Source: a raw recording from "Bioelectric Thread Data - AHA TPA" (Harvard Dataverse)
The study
Bioelectric threads are fibrin threads seeded with human iPSC-derived cardiomyocytes (WTC-GCaMP6f line), meant to carry excitation between pieces of heart tissue. Here one healthy, Langendorff-perfused rat heart received three sutures in turn; repeated trials on it are not independent samples.

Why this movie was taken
It is one of several trials with suture 2 stitched into the left ventricle, part of a proof-of-concept test of delivering threads by suturing. No stimuli appear on the trigger channel; other suture 2 trials were paced at 0.5 Hz. Left: raw fluorescence, grey (gamma 0.7; inferred green camera). Right: dF/F, 0-10%, square-root scale, black-purple-orange-pale yellow, against a 4 s running resting baseline, lightly smoothed, damped in dim areas. The channel mixes GCaMP6f calcium (human cells only) with weak rat di-4-ANEPPS voltage signal (1-2%, brightening on depolarisation). The whole recording, 0-8.18 s, is shown as 409 frames of 20 ms, averaged from 1 ms frames; 100x100 pixels enlarged 3x; field about 10 mm per panel (last logged value). Motion is not corrected, so edge or texture flicker can be movement, and glow beside tissue scattered light. Use of a contraction blocker is not recorded; structures are unlabelled.

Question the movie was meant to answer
Without pacing, what fluorescence changes, if any, occur in the heart and sutured thread, where and when?

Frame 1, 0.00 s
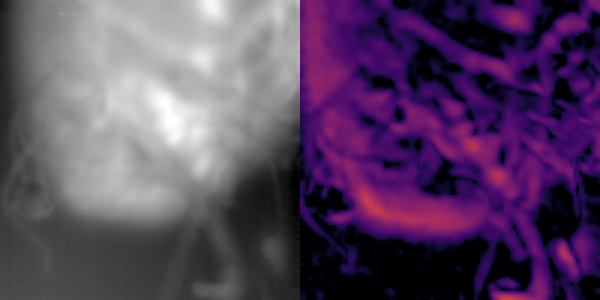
The rat ventricle is living muscle kept going by coronary perfusion. In such hearts the pacemaker normally starts each beat, conduction tissue and gap junctions spread depolarisation through the wall within tens of milliseconds, and calcium entry and release then drive contraction. The sutured graft is a fibrin thread carrying human cardiomyocytes, whose GCaMP6f brightens as cytosolic calcium rises with each excitation and fades more slowly as calcium is pumped away. Rat myocytes lack GCaMP and report only a 1-2% di-4-ANEPPS voltage signal. With no pacing, the trial asks whether the heart and the thread show activity of their own, and whether the two are linked in time.

A neighbouring trial in the same view shows where the living thread lies: there, large calcium transients run from inside the wall beside the narrow junction, out through the junction, along one of the two slender structures and into the hooked end below. The other slender structure and the looping filaments beside the ventricle stay silent there, so they are probably suture or unseeded thread. Here the thread shows no such rise at the start. The raised fluorescence along the rounded free margin, probably near the apex, also looks larger than rat voltage dye should give, so displacement of the heart probably contributes. One frame cannot separate a beat from movement or drift; repetition and timing will be the test.

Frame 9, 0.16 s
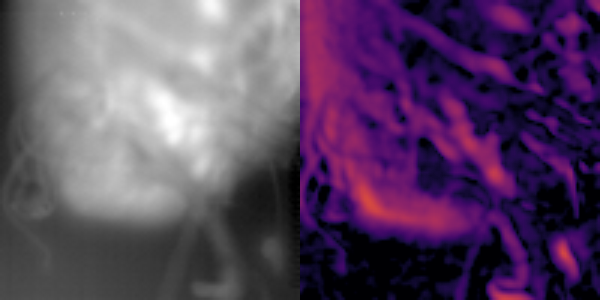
The rat ventricle appears to fire one spontaneous action potential here. Until 0.08 s the signal hardly changes; at 0.10 s nearly the whole visible heart brightens together, and by 0.14 s most of this extra signal has gone. Such a brief, small, heart-wide rise fits di-4-ANEPPS reporting depolarisation and fast repolarisation, since rat ventricular action potentials are short. Activation crosses the field within about one 20 ms frame, too fast to show where it began. The surroundings stay dark, which argues against a lamp flicker, although dim areas are damped.

From 0.10 s the heart also begins to shift toward the looping filaments, by only about 15 µm so far, carrying the filaments with it. That is more like a sway of the whole preparation than local shortening of one wall, though the beat may have set it off. The margin's glow persists before and after the flash, so it is mostly a standing offset from displacement or drift, not this beat.

The thread, from its bed in the wall to the hooked end, shows none of the slower, lasting rise expected of GCaMP6f, so this beat gives no sign of capturing it.

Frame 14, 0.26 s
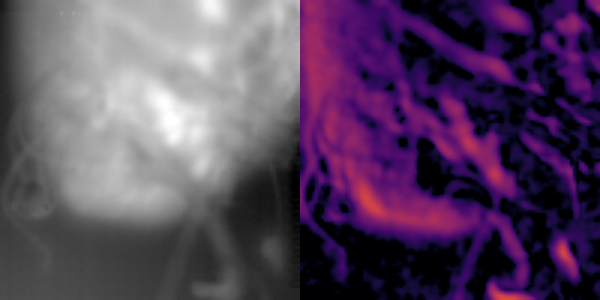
The rat ventricle finishes repolarising and then rests electrically. The last weak, diffuse signal over the heart, clearest near the margin on the side toward the junction, drains away between 0.16 and about 0.20 s and stays low through 0.24 s. The whole upstroke and recovery thus last roughly 80-100 ms, which suits a rat action potential, shortened by strong transient outward potassium current. The faint speckle returning at 0.26 s is no larger than frame-to-frame noise, so it is not a second beat.

The heart is not mechanically still. Its shift toward the looping filaments reaches about 20 µm near 0.20-0.22 s, roughly 100 ms after the upstroke, and has begun to reverse by 0.26 s. As it does so, tissue beside the junction turns dark with sharp edges, as moving texture would. Heart, filaments and slender structures move together and the wall hardly deforms, so any twitch is very small; whether contraction was blocked is not recorded.

The thread stays at its resting level in the 160 ms after the upstroke, so there is still no sign of a calcium transient following this beat.

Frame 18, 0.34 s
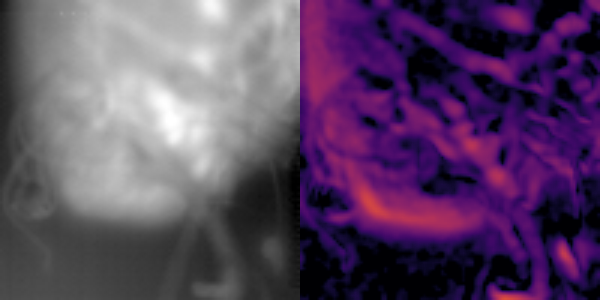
The heart and the structures attached to it swing back, with no second beat. From about 0.28 s to 0.34 s, weak signal builds steadily around the narrow junction where slender structures leave the ventricle and spreads into the neighbouring wall. As it builds, the slender structure that is not the thread loses its signal, while the thread's outer arm gains a parallel band along its outer side, with a dark gap between. Paired gain and loss across edges is what small displacement produces, and the whole preparation is indeed moving about 20 µm toward the junction over this time. GCaMP6f calcium should instead brighten the thread along its own length, and an action potential would light the ventricle within about a frame.

The return begins roughly 120 ms after the upstroke. Relaxation of a weak twitch or recoil of a heart swinging on its cannula could both do this, and one cycle cannot separate them. A calcium rise of the size this thread gives in a neighbouring trial, tens of percent, would be obvious through such movement, so the thread is not firing. The margin's offset persists largely unchanged.

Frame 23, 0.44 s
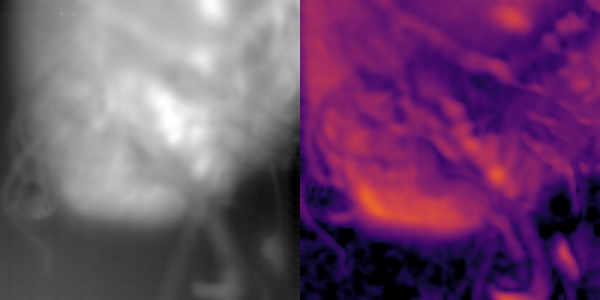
The rat ventricle fires a second spontaneous action potential, so it has a beat of its own rather than one isolated event. From 0.34 to 0.42 s the wall shows no voltage signal above noise; at 0.44 s diffuse signal rises over nearly the whole visible heart within one frame, while most of the background below stays dark. This repeats the flash at 0.10 s, giving an interval of about 340 ms, or roughly 175 beats per minute: slower than many isolated rat hearts, but only one cycle. Conduction is again too fast to show the origin. The rise looks weaker in a band across the upper-middle ventricle, perhaps from later activation or uneven dye.

The heart reaches the far end of its swing toward the junction near 0.36 s and has only just begun to return by this upstroke, so it is moving at about the rhythm of the beat. The thread shows no calcium rise before or at this upstroke, in the wall, along its outer arm or in its hooked end, so nothing suggests that it triggered the beat.

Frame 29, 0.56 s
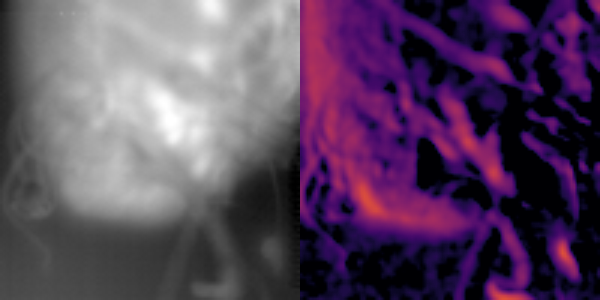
The rat ventricle repolarises after its second beat, and the preparation swings as it did after the first. Diffuse voltage signal stays high through 0.46 s, falls sharply by 0.48 s and is mostly gone by 0.52 s, again lasting roughly 80 ms.

As it goes, the outer band beside the thread's arm disappears and the other slender structure regains signal, undoing the change seen at 0.28-0.34 s. Ventricular tissue beside the junction turns dark with sharp edges, then holds steady at 0.54-0.56 s. The whole heart is moving about 20 µm toward the looping filaments and reaches its far position near 0.56 s, about 120 ms after the upstroke, close to the delay of the first cycle. Movement therefore looks linked to the beat: a weak twitch may push the suspended heart. The wall itself hardly deforms, so this is not clear evidence of shortening.

The dark tissue matters because the thread enters the wall there. A calcium transient would turn it bright, not dark, and neither it nor the thread's outer arm and hook shows one.

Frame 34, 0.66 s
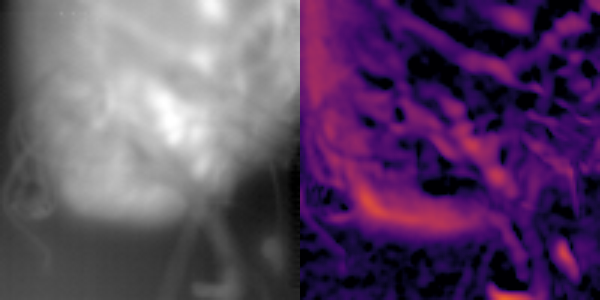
The preparation swings back toward the junction, with no new action potential. The heart holds its far position near the looping filaments until about 0.58-0.60 s. From 0.62 to 0.66 s, the dark, sharp-edged tissue beside the junction fills in gradually, the slender structure that is not the thread fades, and a faint parallel band returns outside the thread's arm. This is the pattern seen at 0.28-0.34 s, at a similar phase of the cycle, so the movement keeps step with the beat. Relaxation of a weak twitch, as calcium returns to the sarcoplasmic reticulum, may contribute; elastic return of the suspended heart would look the same, because heart, filaments and slender structures all move together.

The change takes several frames and stays strongest at edges, unlike the single-frame, heart-wide voltage upstrokes. The filling-in lies where the thread enters the wall, so a delayed GCaMP6f rise has to be considered. It is only a return from below baseline, under one percent, and is matched by loss elsewhere; the thread shows no distinct calcium transient.

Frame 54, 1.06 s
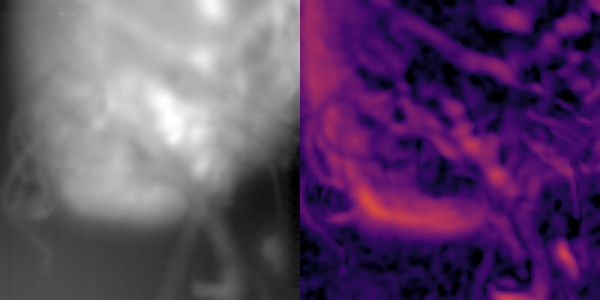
The rat ventricle fires a third time, so its spontaneous rhythm now looks regular. The wall rests at 0.72 s, diffuse voltage signal begins at 0.78 s and covers nearly the whole visible heart at 0.80 s, and most has gone by 0.86 s. The upstroke falls about 360 ms after the second, close to the earlier 340 ms. Whether the sinus node or a lower pacemaker drives it cannot be told here.

The same upper-middle band is weak again, with under 1% signal against nearly 3% in the rounded lobe, and does not light up later, so uneven dye or optical coupling now seems likelier than late activation.

The heart sways toward the looping filaments after this beat too, reaching its far position around 0.84-0.90 s, about 80 ms after the upstroke, and is back by about 1.02 s. Three cycles with a similar delay suggest that each beat drives the sway, though the wall hardly deforms. The thread shows no calcium transient in the wall, along its arm or in its hooked end, so capture remains unsupported.

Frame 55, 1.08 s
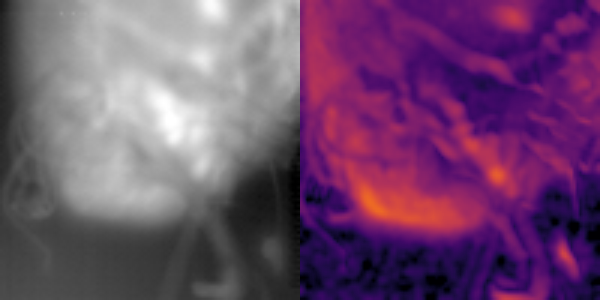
The rat ventricle fires a fourth spontaneous action potential, and this one is early. Between 1.06 and 1.08 s, diffuse voltage signal rises over nearly the whole visible heart, while the bath below stays dark. Only about 280 ms have passed since the beat at 0.80 s, against 340-360 ms for the two cycles before. A premature beat can come from an irritable spot in the ventricle, the atria or the conduction system, or from re-entry; touch or stretch at the suture is possible but only a guess. What follows, a pause or an immediate return to rhythm, should help.

The weak upper-middle band also gains a little signal in this same frame. The tissue there probably depolarises with or soon after its neighbours but reports less voltage, which favours uneven dye or optics over conduction block.

The bright spot near the junction rises along with the surrounding ventricle, on top of signal it already had, so it need not be GCaMP6f. The thread shows no calcium rise before or during the upstroke, in the wall, along its arm or in its hooked end, so thread excitation did not visibly start this early beat.

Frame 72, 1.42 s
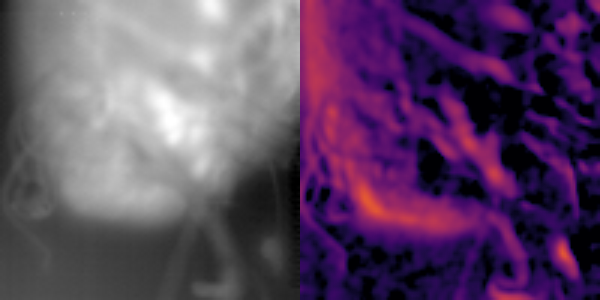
The rat ventricle repolarises from the early beat and then pauses, with no fifth action potential by 1.42 s. The early beat also spread differently: at 1.10 s the wall farther from the free margin, probably toward the base, is about as bright as at 1.08 s, whereas after the earlier beats it had already dropped well below its peak by the next frame. The free lobe falls on its usual schedule. The basal side therefore lags by an estimated 4-5 ms more than usual, which points to a ventricular origin nearer the lobe or out of view rather than normal conduction, though 20 ms frames only allow an estimate.

The voltage signal is mostly gone by 1.14 s and the wall stays electrically quiet. No sinus beat appears near 1.15 s, where the old rhythm predicts one, as expected if it found the ventricle refractory.

The heart keeps swaying. It reaches the looping-filament side by about 1.16 s, returns by 1.32 s and is moving back at 1.42 s without any ventricular upstroke. So this movement is not a new ventricular contraction: free swing, or atrial contraction out of view, could cause it. The thread stays silent.

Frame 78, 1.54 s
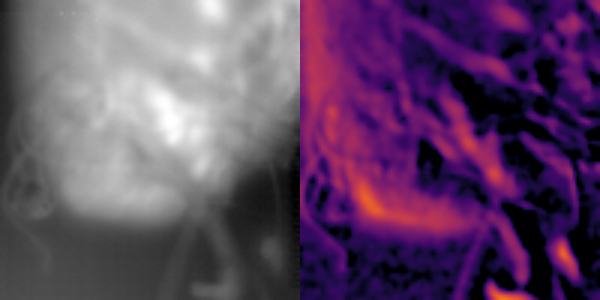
The rat ventricle's normal rhythm returns after the pause. Voltage signal begins at 1.48 s, covers nearly the whole visible heart at 1.50 s and is largely gone by 1.54 s. This upstroke comes about 420 ms after the early beat and 700 ms after the beat at 0.80 s, which is two normal cycles of 350 ms. Such a full compensatory pause is what a premature ventricular beat gives when the pacemaker upstream is not reset. The shape of this flash is ordinary; it looks brief because the upstroke falls late in the 1.48 s frame, much as in the beat at 0.80 s.

The heart is already near the end of its swing toward the looping filaments as this upstroke arrives, with the dark, sharp-edged tissue beside the junction present since 1.42 s. Movement therefore came before excitation here, unlike in the first cycles, so the swing is not simply this beat's contraction; atrial contraction just before the beat, or free swing, could account for it.

The spot near the junction rises and falls with its surroundings, too fast for GCaMP6f, and the thread shows no transient.

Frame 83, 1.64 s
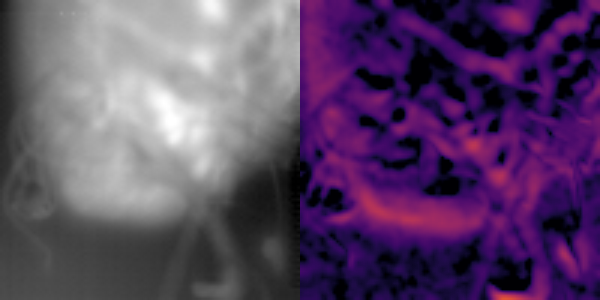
The preparation swings back toward the junction after the 1.50 s beat, while the ventricle rests electrically. From 1.56 s the dark, sharp-edged tissue beside the junction starts to fill in, fastest through about 1.60 s. The slender structure that is not the thread fades as the outer band beside the thread's arm returns, and by 1.62-1.64 s the familiar pattern is nearly settled.

The return starts within about 40 ms of the upstroke, far sooner than the 80-120 ms of the first cycles. Contraction and relaxation cannot run that fast in a ventricle whose action potential has only just ended, so this movement is mainly swing that the beat did not start. The early beat and pause have shifted excitation relative to the swing. The movement is also larger, about 35 µm against 20 µm before.

The margin's glow dims as the heart moves, so position contributes to it. The streak near the junction breaks into separate spots, as moving edges would. The thread's bed in the wall lies in the tissue that fills in, but shows no GCaMP6f-like rise there, along the arm or in the hooked end.

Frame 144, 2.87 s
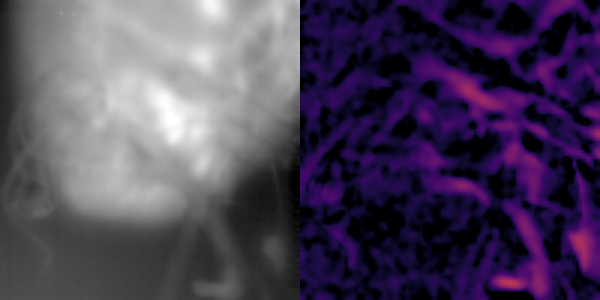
The rat ventricle beats steadily while the whole heart shifts position. Heart-wide voltage signals come at about 1.84, 2.18 and 2.53-2.55 s, each about 340 ms after the last and each mostly gone within 60-80 ms, so the rhythm recovered at once after the pause.

Between about 2.2 and 2.6 s the preparation moves roughly 40-50 µm away from the bath, with its largest sideways swing so far, up to about 70 µm in mid-ventricle. The free margin's standing glow disappears, and by 2.65-2.79 s the margin lies at or below baseline, because the tissue edge has withdrawn. The action potentials before and after are alike and on time, so the beat neither caused the shift nor suffered from it. A change in perfusion pressure, chamber volume or tension on the cannula is likelier. In neighbouring trials a similar shift returns about every 8 s, out of step with the beat, which fits an outside mechanical cause.

The thread's outer arm shows as a continuous band by 2.65 s, but its raw fluorescence changes by only about 1%, so this is its edge displaced, not a calcium transient.

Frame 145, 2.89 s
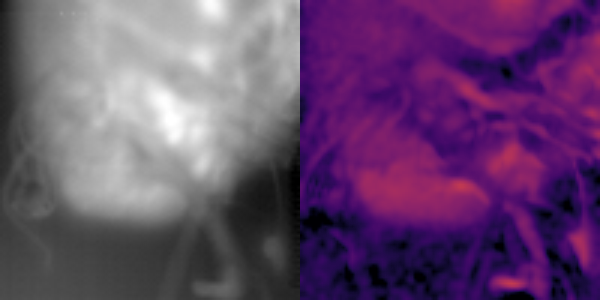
The rat ventricle fires another spontaneous action potential. Between 2.87 and 2.89 s, diffuse voltage signal rises over nearly the whole visible heart within one frame, strongest in the rounded lobe at the free margin and in the tissue beside the junction, while most of the bath stays dark. The streaks that built up by 2.87 s keep their places under this rise, so they were probably movement, not a slow start to the beat.

The upstroke comes about 360 ms after the previous one and about 1.39 s after the 1.50 s flash, exactly the four cycles counted between them. The shift in the heart's position has therefore not disturbed its rhythm.

The upper-middle band and the tissue between lobe and junction gain less signal. Part of this region has the brightest resting fluorescence, so voltage-insensitive light may dilute its fractional change. The thread gains only the same brief, weak light as its surroundings, under half a percent along its outer arm, so nothing suggests that it led this beat.

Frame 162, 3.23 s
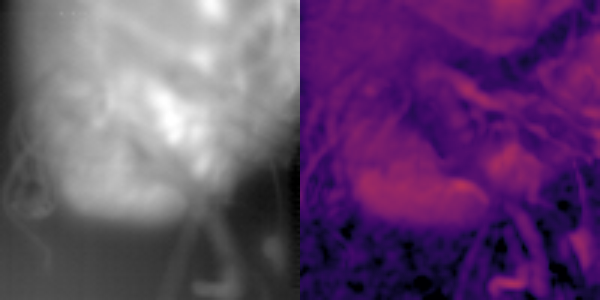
The rat ventricle completes another cycle and fires again, so its spontaneous rhythm continues without pacing. The voltage signal from the 2.89 s beat has mostly drained away by 2.95 s and is gone by 3.01 s, as fast repolarisation predicts. The heart then rests until at least 3.17 s, and by 3.23 s signal again covers nearly all of it while most of the bath stays dark. The new upstroke comes about 340 ms after the last.

Between beats, the rounded lobe dips below baseline at 3.01-3.05 s and has largely recovered by 3.11-3.17 s. A small change of position probably explains this better than hyperpolarisation, although the heart's sway is at its smallest here, under about 10 µm in mid-ventricle. With so little movement after a full-sized action potential, any twitch must be weak.

The curved streak on the lobe persists through rest, so part of the brightness I assigned to voltage there at 2.89 s was a standing offset. The weak regions again gain less signal. The thread, including its hooked end, shows no GCaMP6f transient before or during this beat, even in this quiet cycle.

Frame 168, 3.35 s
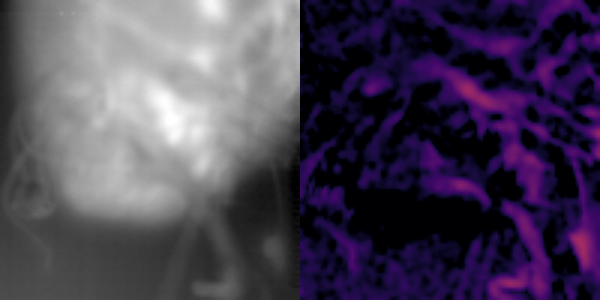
The rat ventricle repolarises after the 3.23 s beat, and the heart begins to sway toward the junction. The heart-wide voltage signal is still strong at 3.25 s, falls to about a third by 3.27 s and is nearly gone by 3.31 s, as expected when potassium currents end a short rat action potential. The rounded lobe stays brightest longest, but it also had the largest signal, so this need not mean later repolarisation.

The lobe then drops below baseline, first along its free edge at 3.31 s and over most of its lower part by 3.33-3.35 s. The same dip followed the 2.89 s beat at a similar delay. True hyperpolarisation would be unlikely to affect only this lobe. The whole preparation is moving in this interval, so the dip mostly reflects tissue edges displaced; a weak twitch may add to it but cannot be separated.

The curved streak on the lobe and the thread's outer arm and hooked end keep the signal they already had. None shows the new, lasting rise expected of GCaMP6f, so the thread again shows no detectable response to the beat.

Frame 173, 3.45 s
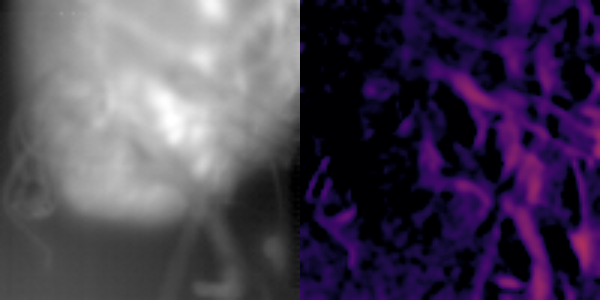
The heart reaches the end of its sway toward the junction, with no new action potential. The rounded lobe stays below baseline through 3.37 s. From 3.39 s its end beside the junction recovers, and by 3.43-3.45 s weak signal fills that end while the dark patch beneath has mostly broken up. The far position, near 3.45 s, comes about 220 ms after the upstroke.

The change is displacement rather than voltage: as the lobe's end recovers, the ventricle's opposite flank, toward the looping filaments, darkens, and the slender structure that is not the thread gains a weak band. Heart and attachments move together by about 15-20 µm, so this need not be the wall lengthening in relaxation; elastic return of the hanging heart would look the same.

The looping filaments gain thin, broken outlines from 3.39 s. They are carried along with the heart and gave no calcium signal when the living thread fired in a neighbouring trial, so these outlines are shifting edges. The thread itself shows no distinct transient.

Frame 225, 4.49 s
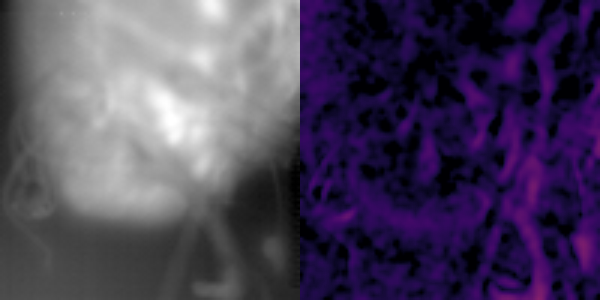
The rat ventricle keeps its spontaneous rhythm. Heart-wide voltage signals come at about 3.57, 3.93 and 4.27 s, 340-360 ms apart, and the last is mostly gone by 4.33 s. The lobe again gains most signal and the upper-middle band least, so the voltage signal spreads and recovers as before.

The sway grows in these cycles to about 35 µm and then shrinks again, although the action potentials stay alike. At 4.15 s the heart shows nearly the same pattern as at 3.45 s, both at the end of its sway toward the junction. The pattern dissolves by 4.23 s, before the upstroke, as the heart swings back. At 4.49 s it returns more weakly, because that swing is smaller. Movement that varies while voltage does not, and that reverses before excitation, looks more like a swinging suspended heart, nudged by beats, than contraction alone; an atrial kick from out of view could add to it.

The looping filaments' thin outlines fade and return with the sway, as passive structures would. The thread shows no transient in the wall, along its arm or in its hooked end after any of these three beats.

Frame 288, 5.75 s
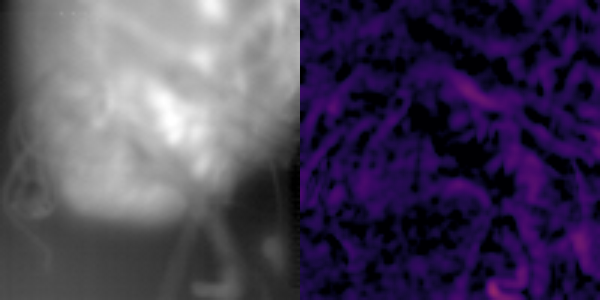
The rat ventricle keeps beating unpaced, with heart-wide voltage signals at about 4.61, 4.95, 5.31 and 5.65-5.67 s, 340-360 ms apart. The last is largely gone by 5.71 s.

The swing keeps its own phase. At 5.49-5.53 s the heart is again at the end of its sway toward the junction, with nearly the same pattern as at 4.49 s. The pattern dissolves by 5.57 s, and by 5.63 s, still before the upstroke, a different one with streaks along the lobe and a spot near the junction marks the side toward the looping filaments. Excitation now arrives as the heart reaches that side, whereas in the first cycles it came about 100 ms earlier. Contraction driven by this beat cannot explain movement that precedes it; swing of the suspended heart, or atrial contraction, can.

By 5.75 s the central ventricle falls to baseline and new edges sharpen as the heart moves back. The hooked end of the thread had its signal before the upstroke, and neither it nor the rest of the thread shows a GCaMP6f transient.

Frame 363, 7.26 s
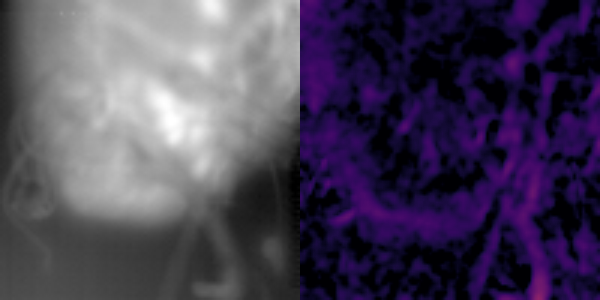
The rat ventricle still beats unpaced, with upstrokes at about 6.01, 6.36, 6.70 and 7.04 s, all 340-360 ms apart. The last signal covers nearly the whole visible heart at 7.04 s, is mostly gone by 7.10 s and has cleared by 7.14 s.

The heart now swings ahead of its beats. It reaches the looping-filament side 60-80 ms before each of these upstrokes and is already returning when the ventricle fires. The streaks on the margin and the spot near the junction, already present at 6.92 s, belong to that position. The swing has thus drifted from following the upstroke by about 100 ms to preceding it, with rhythm and action potentials unchanged. Beat-locked contraction alone would keep a fixed delay, so swing of the hanging heart probably dominates; atrial contraction could add to it.

After excitation, signal moves toward the junction side, and the margin begins to refill by 7.26 s. One slender structure gains a lasting band by 7.14 s while the thread's hooked end loses signal. A travelling calcium transient would raise both arm and hook by tens of percent, so this is displacement.

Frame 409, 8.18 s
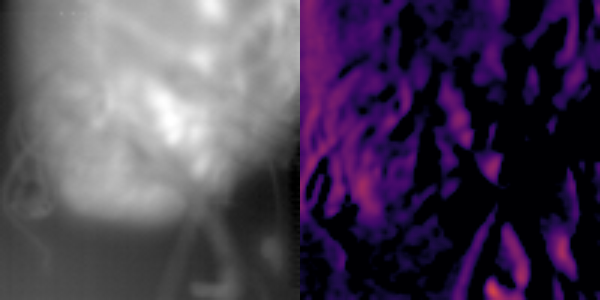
The rat ventricle ends the recording still in its unpaced rhythm, with upstrokes at about 7.40, 7.74 and 8.08 s, 340-360 ms apart. The last signal covers most of the heart at 8.08-8.10 s and has mostly gone by 8.14 s.

The swing has grown again to about 30-40 µm. The heart lies toward the looping filaments near 7.76-7.84 s, moves toward the junction by 7.96-7.98 s, and begins its return at 8.02-8.06 s, just before the last upstroke. The sharp-edged pattern of the final frames marks the looping-filament side again, reached about 40 ms after the upstroke. The delay has therefore changed once more while the action potentials have not, so movement and excitation share a rate but not a fixed phase.

The slender structures brighten and fade with each swing, and bright edges swap sides, as displacement predicts. The thread's wall segment, outer arm and hooked end give no separate, lasting calcium rise here. The heart therefore beats without visibly exciting the thread, and the thread shows no activity of its own; neither result tells whether its cells are alive or whether it could conduct if stimulated.

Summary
The perfused rat ventricle beats on its own: each action potential normally spreads through conduction tissue and gap junctions. There are 24 heart-wide voltage flashes between 0.10 and 8.08 s, averaging about 347 ms apart (173 beats per minute). Each covers the visible heart within one or two 20 ms frames and has mostly faded 60-80 ms later, as suits short rat action potentials. The rhythm is regular except for one early beat at 1.08 s.

Movement is small. The whole preparation sways by about 10-70 µm and the wall deforms by under about 0.3%, so little contraction is visible; a contraction blocker would explain that but is not recorded. The sway follows the upstroke by about 100 ms at first, later coincides with it, and near 6-7 s precedes it.

Calcium transients in a neighbouring trial mark the living thread: from the wall beside the junction, along one slender structure, to the hooked end. Here it stays silent throughout.

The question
Answered for both parts at this resolution. In the heart, brief di-4-ANEPPS signals of about 1-3% recur without pacing, strongest in the rounded free lobe, at 0.10, 0.44, 0.80, 1.08 and 1.50 s and then every 340-360 ms to 8.08 s. Slower regional patterns between flashes are mostly displacement. In the thread, no calcium transient occurs in 8.18 s: its outer arm and hook stay within about 1.3%, whereas the same thread rises by 40-106% when it fires in the neighbouring trial. The thread gains only the brief flash of its surroundings, probably scattered or background light. The 24 heartbeats therefore show no sign of capturing the thread, and no thread event starts a beat. This silence shows neither dead cells nor lost conduction, since two neighbouring unpaced trials contain only three thread events in about 33 s. The site where each heartbeat starts is unresolved.

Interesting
1. The beat at 1.08 s comes early (280 ms) and the next late (420 ms), together two normal cycles. The wall away from the free lobe also lights an estimated 4-5 ms later than in the other beats. Both fit a premature ventricular beat with a full compensatory pause, leaving the pacemaker unreset. Timing is sure, origin moderately so; no thread signal preceded it. Test with ECG and activation maps from the 1 ms frames.

2. The thread lies inside beating muscle yet ignores it. In infarcted rat hearts, human cardiomyocyte patches on the surface beat slowly and uncoupled at 4 weeks, while all detected grafts within the wall followed the host (PMC4498815). A newly stitched thread has probably not formed gap junctions with the wall, and fibrin or injured tissue may separate them. In neighbouring trials, thread events run from the wall outward or from the outer end inward, so the thread can fire by itself. Test by pacing heart and thread separately, and by connexin 43 staining.

3. Between about 2.2 and 2.6 s the heart shifts 40-50 µm and the margin's standing signal drops, with no break in rhythm. Neighbouring trials show such shifts about every 8 s, so perfusion or volume cycling is likelier than the heartbeat. The sway's drifting phase also suggests a swinging heart, perhaps with an atrial kick. The shift is clear, its cause unsure. Test with perfusion pressure, atrial electrograms and motion tracking, with and without blebbistatin.

